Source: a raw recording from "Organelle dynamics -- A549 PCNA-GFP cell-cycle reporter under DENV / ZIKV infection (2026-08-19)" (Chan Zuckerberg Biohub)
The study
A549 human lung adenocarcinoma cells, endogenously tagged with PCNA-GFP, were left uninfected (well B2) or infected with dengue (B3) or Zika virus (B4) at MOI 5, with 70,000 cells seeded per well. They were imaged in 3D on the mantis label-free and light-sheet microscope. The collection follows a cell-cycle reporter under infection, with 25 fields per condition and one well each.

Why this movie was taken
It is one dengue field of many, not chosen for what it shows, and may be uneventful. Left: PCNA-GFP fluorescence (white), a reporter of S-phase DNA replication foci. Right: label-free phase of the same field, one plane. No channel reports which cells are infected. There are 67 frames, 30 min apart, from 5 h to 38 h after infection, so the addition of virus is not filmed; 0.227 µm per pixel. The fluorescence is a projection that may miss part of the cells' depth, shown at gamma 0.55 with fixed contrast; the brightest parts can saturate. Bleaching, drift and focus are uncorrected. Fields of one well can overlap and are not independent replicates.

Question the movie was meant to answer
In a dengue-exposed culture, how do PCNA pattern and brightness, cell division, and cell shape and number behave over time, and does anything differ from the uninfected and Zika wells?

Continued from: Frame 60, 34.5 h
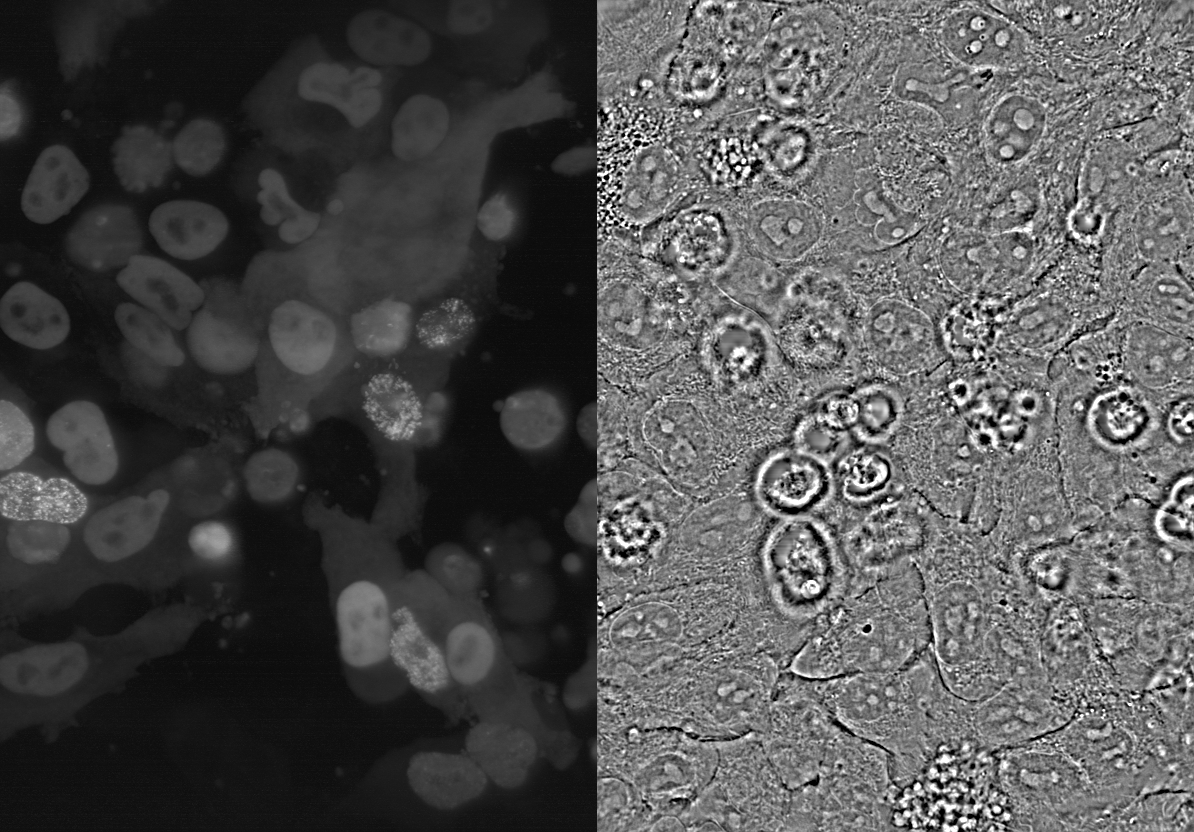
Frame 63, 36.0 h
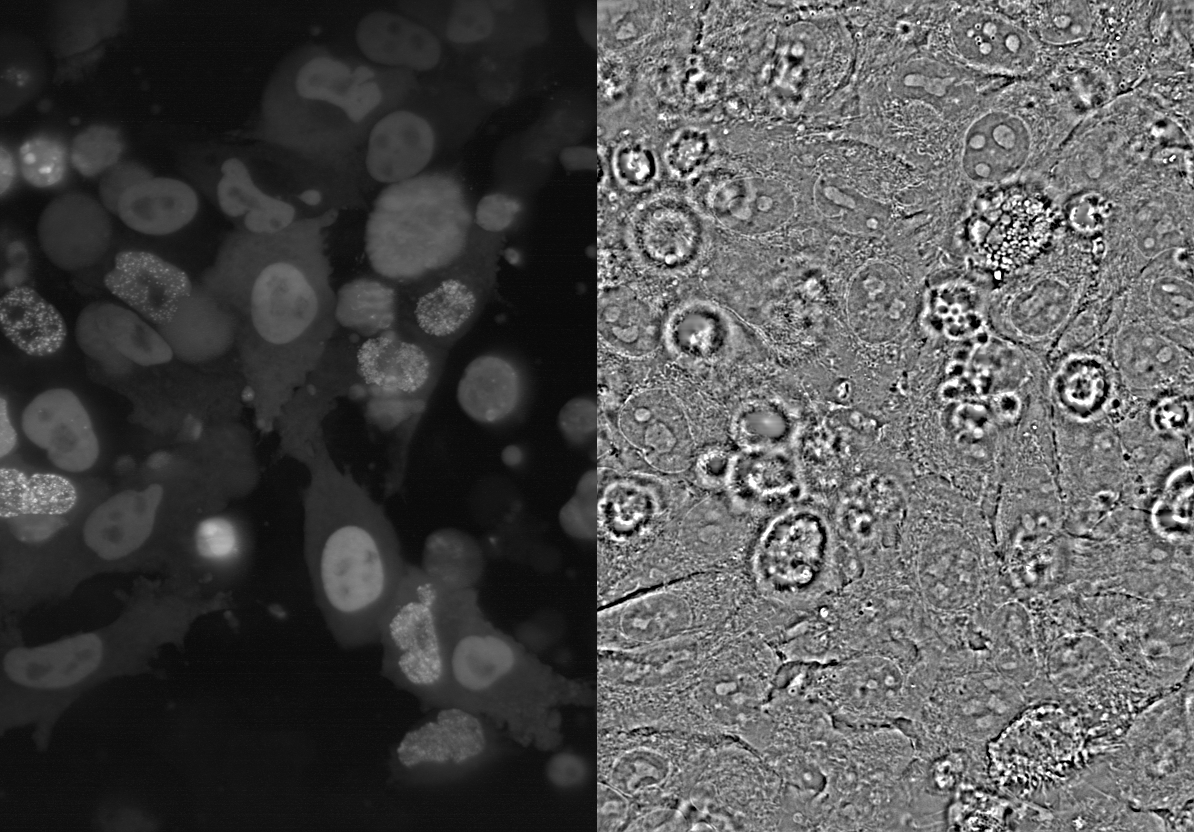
A large, thinly spread cell above the central nucleus is collapsing, probably dying, after PCNA had lost its nuclear concentration. At 34.5–35.0 h PCNA was spread almost evenly through it, yet two touching nuclei with nucleoli were still outlined in phase. Those nuclei held about 2.4 times the cytoplasmic level at 24.5 h and faded to near parity by about 32 h, so nuclear retention or import was probably lost gradually while the nuclei kept their shape; an overlying cell could contribute. Dengue is known to deplete nucleoporins within 24 h of infection in other cells [PMC7354628], but general stress could also open the barrier. By 35.5 h the cell had retracted to a spiky-edged mass, and by 36.0 h it was a compact, granular body. The persisting nuclei, heavy blebbing and lack of a chromosome plate argue against mitosis.

In the upper left, a smooth nucleus shrank by 35.0 h and was only dim remnants by 35.5 h, a rapid death from G1 or G2.

Replication still starts nearby: the left-edge nucleus gained faint foci at 35.5 h and dense ones by 36.0 h, and an elongated nucleus followed by 36.0 h while its touching partner stayed smooth. A speckled nucleus at the lower edge is ambiguous, because blebbing overlies it and its neighbour is no longer distinct. The nuclei that finished S by 33.0 h remain undivided. Death and S entry still coexist.

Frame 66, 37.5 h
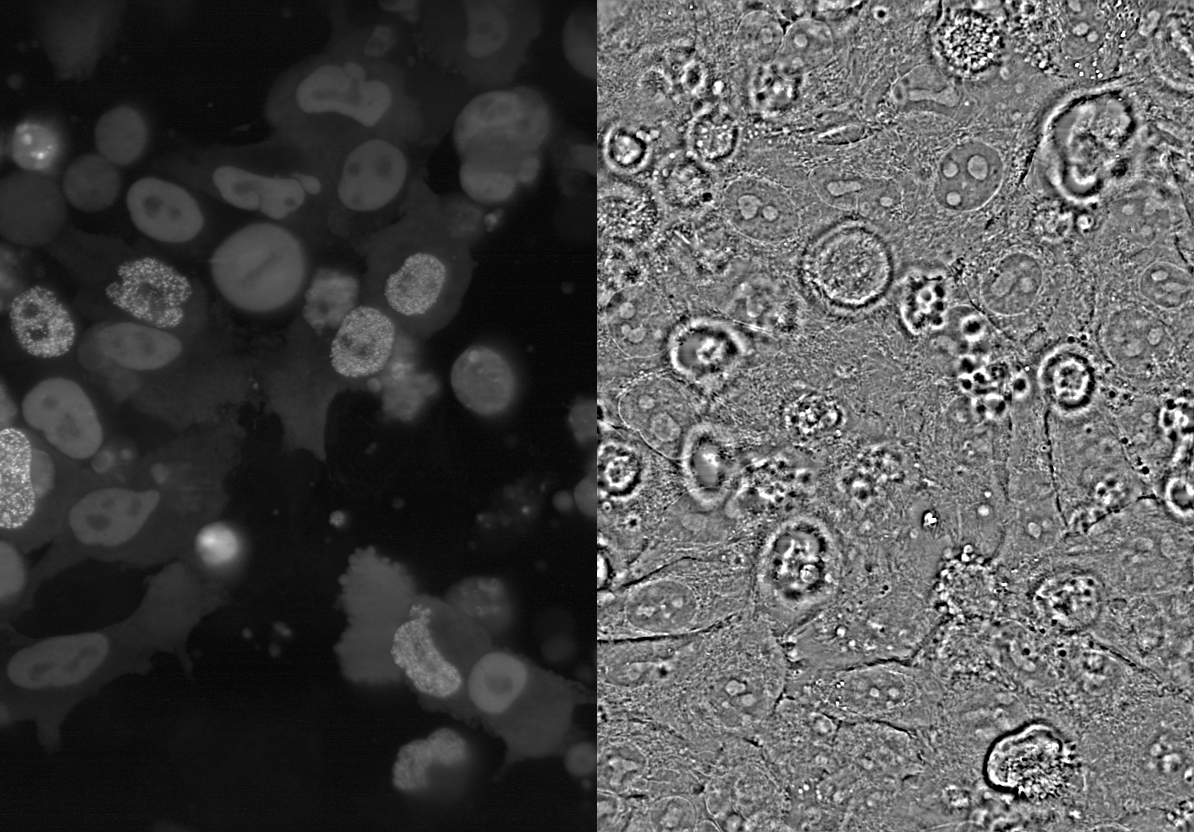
Mitosis resumes. Both cells that finished S phase by 33.0 h now leave G2 after about four hours, so their G2 ended rather than arrested. In the central cell, the nucleus was intact at 37.0 h as the cytoplasm drew in. By 37.5 h the cell is round, with PCNA released throughout except at a chromosome plate, so envelope breakdown and metaphase alignment fit within 30 min. The cell below the gap was round with dispersed PCNA by 37.0 h, but is ragged and blebbing at 37.5 h without resolved daughters. That could be blebbing as it divides or death in mitosis.

Replication continues: two nuclei beside the central cell keep dense foci, and the elongated nucleus's foci are brighter and more separate while its touching partner stays smooth. The narrow nucleus is still in S after more than seven hours.

The speckled lower-edge cell rounded and blebbed as its foci blurred, probably dying, though focus may contribute. Dengue has not uniformly blocked mitotic entry here; which cells are infected remains unknown.

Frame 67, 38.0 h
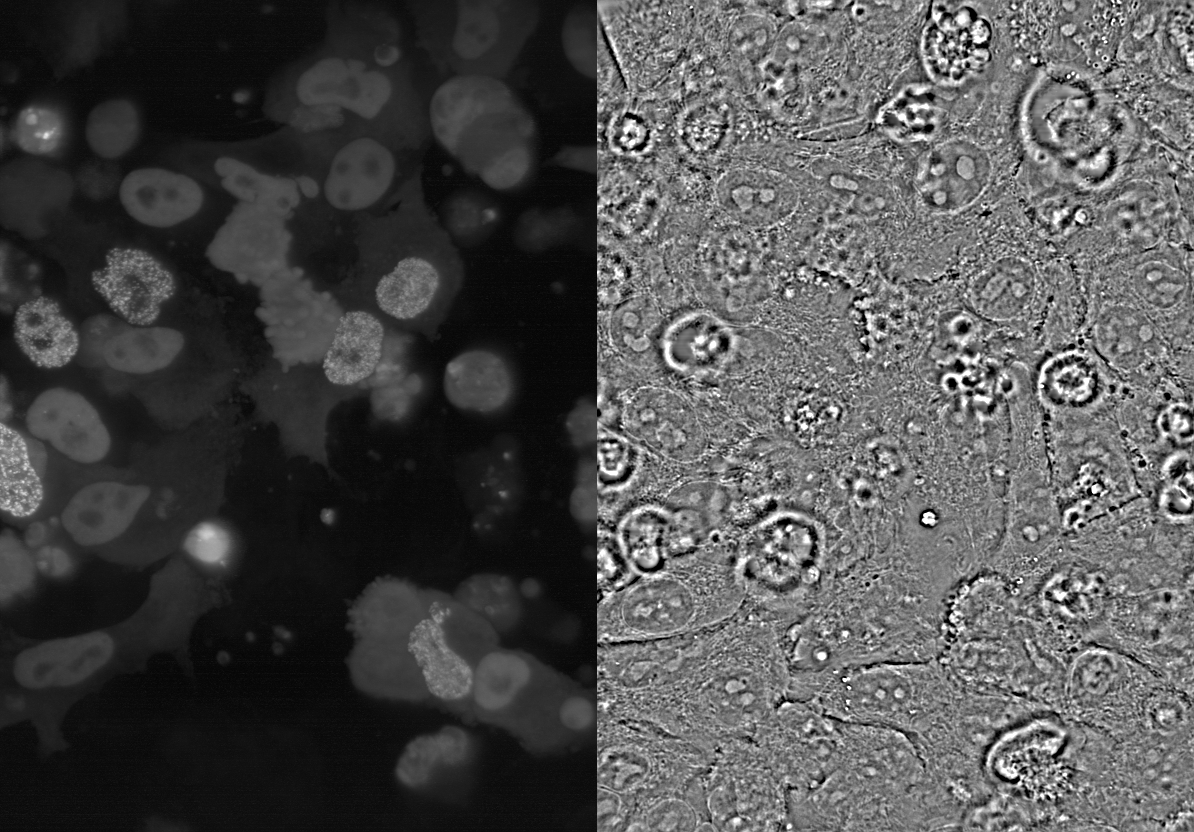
The central cell completes division here, moving from metaphase to two daughters within half an hour, so its chromosomes evidently passed the spindle checkpoint. By 38.0 h two ragged-edged cells lie end to end, with PCNA spread evenly through each and no distinct nucleus yet. The blebbing outline probably reflects cortical contraction as they exit mitosis and spread again, while PCNA still awaits nuclear import.

The cell below the gap looked just as ragged at 37.5 h and is now smoother and spreading, with a PCNA-diffuse body on either side of the narrow nucleus. That favours blebbing during division over the death in mitosis I had allowed for, although the second daughter is partly hidden.

Nearby nuclei keep their replication foci, including the narrow one, while a rounded cell at the upper edge swells into large blebs, probably dying. Division, replication and death therefore still coexist at 38 h; attributing the deaths to dengue needs the uninfected and Zika wells.

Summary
PCNA loads onto DNA at replication sites and returns to the nucleoplasm when copying ends, so its pattern follows the cell cycle. At 5.0 h the A549 sheet was asynchronous, with fine-foci, coarse-foci and smooth nuclei side by side. Through 12 h cells entered S, finished it and divided. Foci typically coarsened and then dispersed within about 30–60 min, sometimes leaving pinpoints at the nuclear rim. At mitosis PCNA spread through the rounded cell, excluded from the chromosome plate, and slowly re-entered daughter nuclei.

The first clear death came in an S-phase cell at 15–17 h. From about 18 h deaths multiplied, often among neighbours and in both S-phase and smooth nuclei, which shrank or fragmented in blebbing cells. Divisions were frequent until 11.5 h, four reporter-positive cells divided between 17 and 20.5 h, and one split at 25.0 h, after which its products lay as a single mass without nuclei. I then saw no clear division until 37–38 h, when two cells that had finished S by 33.0 h divided after roughly four hours in G2. Replication continued throughout, including new S entry at 34–36 h.

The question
This movie shows cycling without a uniform block, fewer divisions with time, and mounting death. The 5.0 and 12.0 h frames show a largely flat, cycling sheet; those at 24.5 and 33.0 h show many rounded, blebbing cells and fragments beside replicating nuclei; at 38.0 h new daughters lie among them.

The comparison fields do differ. A second dengue field and one Zika field also filled with rounded, blebbing cells, while two uninfected fields stayed largely flat, replicating and dividing, with few deaths. By 38 h strongly roughened cells covered about 9–10% of both dengue fields and 6% of the Zika field, but under 2% of the uninfected ones. Field-wide PCNA signal ended lower than it began in the dengue and Zika fields and higher in the uninfected ones, so bleaching alone is an unlikely cause; cell loss and PCNA leakage could contribute. This supports virus-associated death over ordinary culture or imaging stress. It remains one well per condition, the uninfected fields were sparser, and no channel marks infected cells. Cells were not counted, so net number is unknown.

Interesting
Replication that fades before death: a nucleus that entered S at 11.5 h lost its foci by about 18 h without a coarse stage and collapsed by 21.5 h; a smaller central nucleus lost foci contrast from 28.5 h and died by 33.0 h. Two central neighbours that entered S together at 9.0 h, one smooth since 21.0 h and the other held in late-S-like foci, collapsed together by 28.0 h. Stalled replication, infection or a shared cytoplasm could explain these. I am confident of the sequences, not the cause. Staining for γH2AX, dengue envelope protein and membranes, with matched tracking in uninfected cells, would test it.

Longer G2: five cells traced before 11 h reached mitosis about one and a half to two hours after shedding their foci, whereas most later ones took three to six and a half, with one exception near 1.5 h at 23–24.5 h. This could reflect infection, crowding or chance; G2 was not traced in uninfected cells, which is the needed control.

Replication soon after division: some daughters regained foci roughly four hours after mitosis, with much PCNA still cytoplasmic. This suggests a short G1 and that incomplete PCNA import does not prevent origin firing. I am moderately sure, since lineages were followed by eye. EdU pulses and a CDK2 sensor would test it.

Loss of nuclear PCNA retention before collapse: in one spread cell two nuclei stayed visible in phase until 35.0 h while their PCNA faded to the cytoplasmic level over about 25–32 h. Dengue and Zika infection deplete nucleoporins in other cells, through the viral protease [PMC7354628], which is one possible cause; an overlying cell or general stress are others. I am tentatively sure; lamin and import reporters with a caspase sensor would separate these.

